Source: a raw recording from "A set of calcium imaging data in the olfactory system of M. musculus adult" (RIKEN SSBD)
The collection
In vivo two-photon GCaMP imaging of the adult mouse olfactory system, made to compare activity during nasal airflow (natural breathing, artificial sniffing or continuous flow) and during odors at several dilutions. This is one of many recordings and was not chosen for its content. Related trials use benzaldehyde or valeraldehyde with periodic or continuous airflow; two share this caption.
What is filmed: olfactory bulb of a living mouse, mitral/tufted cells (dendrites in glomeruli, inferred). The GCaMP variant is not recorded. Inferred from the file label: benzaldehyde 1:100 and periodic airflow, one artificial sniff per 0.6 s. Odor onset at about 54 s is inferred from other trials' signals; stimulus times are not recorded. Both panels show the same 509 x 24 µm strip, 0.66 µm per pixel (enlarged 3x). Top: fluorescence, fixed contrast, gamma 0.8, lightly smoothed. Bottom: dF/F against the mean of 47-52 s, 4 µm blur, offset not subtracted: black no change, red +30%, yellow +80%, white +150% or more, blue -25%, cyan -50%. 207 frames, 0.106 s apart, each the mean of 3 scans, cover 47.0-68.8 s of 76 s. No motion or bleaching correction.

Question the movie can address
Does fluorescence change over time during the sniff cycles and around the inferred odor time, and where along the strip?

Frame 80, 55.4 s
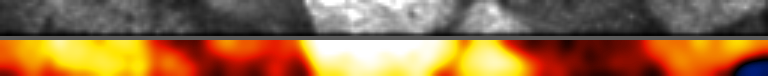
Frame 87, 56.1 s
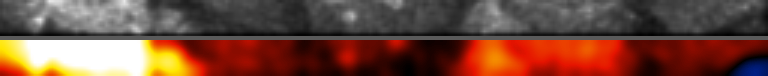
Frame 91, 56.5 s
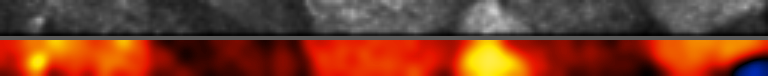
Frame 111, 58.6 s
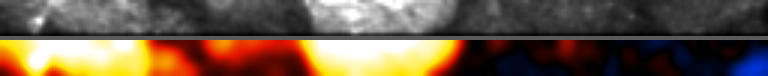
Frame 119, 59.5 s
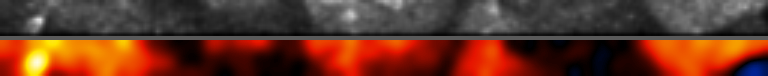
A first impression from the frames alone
A sharp-edged neighbour is suppressed from the first odor sniff, then swings above average when odor ends. Frames: at 55.4 s the endmost tufts jump to about 50-60%, while the corner fails to make its expected airflow rise and stays below average. It remains below through the odor volleys. Between 61.1 and 61.3 s it flips to about 18% above average while the endmost tufts are low, then cycles every 0.6 s. Inference: because suppression is present on the first odor sniff, it need not build up over repeated bursts. It could be fast lateral inhibition, or benzaldehyde directly reducing the basal or pressure-driven activity of that receptor (antagonism or inverse agonism). The second would mean that odor can cancel an airflow signal in the nose. The abrupt reversal fits release from either process.

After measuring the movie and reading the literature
Odor dims one patch, which rebounds afterwards
In one mouse smell centre, one small patch that pulses with each artificial sniff dimmed from the first sniff of benzaldehyde in both repeated trials, stayed dim for about six seconds, and then pulsed more strongly than before once the odor ended.

What cannot be tested comes first. The movies contain no sensory-axon or glutamate signal and no drug, so they cannot say whether benzaldehyde acts in the nose or in the bulb. Valeraldehyde trials miss the patch, so odor specificity is also open.

What is seen concerns one small patch, cut by the strip edge, in what appears to be one animal. A dark seam separates it from the endmost glomerulus. Before odor both brighten with each artificial sniff. With benzaldehyde the endmost tufts respond strongly and the patch dims. In 18 of 18 odor cycles across two trials its peak lies below every pre-odor peak; in 24 of 24 later cycles it lies above every one, by only 0.01 at the closest in movie 147. Means fall by 33% and 36%, and troughs fall too. About 45% of the rhythm remains; whether it is the patch's own or partly light from its neighbour is unsettled.

Suppression begins on the first odor sniff and does not wane significantly. At odor end the patch moves from -34% to +46% in about 0.2 s, and 147 behaves likewise. Continuous airflow gives a 25-34% fall before drift starts, so steady signal is lowered as well; no overshoot follows, but drift and clipping weaken that comparison.

Could processing have made this? Each frame averages three scans, so events closer than 0.1 s cannot be ordered. The smoothing, unknown offset and baseline choice change percentages, and the narrow strip hides other glomeruli. None would produce opposite, odor-timed changes in neighbours with a stable seam and no vertical shift. The excerpt ends at 68.8 s, so the rebound's full length is unknown.

The cause is balanced. Favouring reduced excitatory input, possibly at the receptor: persistence, prompt return while the brightest glomeruli remain bright, and published glutamate loss in suppressed tufts. Favouring lateral inhibition: in both trials another glomerulus is excited one frame before the patch falls, and sparse, distance-independent inhibition is known. The bright neighbour rises after the patch falls in 147 only; in 146 they change in the same frame. I give the two about 45% each. First-sniff onset shows that slow build-up is unnecessary, as the first reader said, but it does not locate the inhibition.

The nearest paper opened is PMC8059884: it reports suppressed mitral/tufted tufts and both candidate causes. What remains is a cycle-by-cycle case in an airflow-driven patch with an offset rebound. The likely source paper was unavailable and may already plot it. Sensory-axon imaging of the same glomerulus, with and without GABA blockade, would decide.

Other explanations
1. Interglomerular inhibition, about 45%, equal to the main explanation. For: in 2 of 2 trials the third glomerulus rises one frame before the corner falls, and in 146 the big and left ones do too; selective inhibition independent of distance is published; overshoot fits release. Against: the third glomerulus fades to near baseline late in the odor while the corner stays low; the corner rebounds while big and left are bright. The adjacent tuft rises after the corner falls in 147 but in the same frame in 146, so it is disfavoured in only 1 of 2 trials. Glomeruli outside the strip are unseen.
2. Centrifugal or presynaptic inhibition, about 7%; untested.
3. Motion, focus, neuropil or processing artefact, under 3% for 146/147.
4. Airflow stopping during odor, under 1%: other glomeruli keep cycling.

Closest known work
Nearest: PMC8059884 (opened), glutamate and calcium in M/T tufts. Same: odor-suppressed tufts below baseline; receptor-level and interglomerular causes both considered. Left as new: an airflow-locked patch followed cycle by cycle through first-sniff suppression and an offset rebound; I did not see this in the passages read.
PMC7335155 (opened): antagonism in sensory neurons, but between odors in mixtures.
PMC6597857 (opened): inhalation-linked M/T suppression, with single slow inhalations.
PMC6367436 (opened): sparse lateral inhibition, optogenetic, spikes.
PMC11908152 (opened): suppressed M/T glomeruli, modelled with interglomerular inhibition.
PMC13116878 (opened): airflow contributes to basal glomerular activity, allowing decreases.
PMC5676773 (abstract; passage search empty): fly receptor inhibition.
Inagaki et al. 2020: cited in a check, not read.

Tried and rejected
Motion in 146/147: rejected. Seam darkening: rejected. Waning over odor cycles: not significant, though the last cycle's peak is the highest in both trials (-0.13, -0.14). Complete loss of rhythm: rejected; leak as sole source of the residual not settled. My earlier claim that onset order disfavours the adjacent tuft held in 1 of 2 trials and is narrowed. Odor specificity: not testable (registration 0.52-0.56, 5 px vertical offset). Lasting suppression after continuous flow: raw -0.3, drift-followed -0.12 to -0.23 with clipping, so unresolved. The 144 frequency fit in a check locked to noise and was not used.

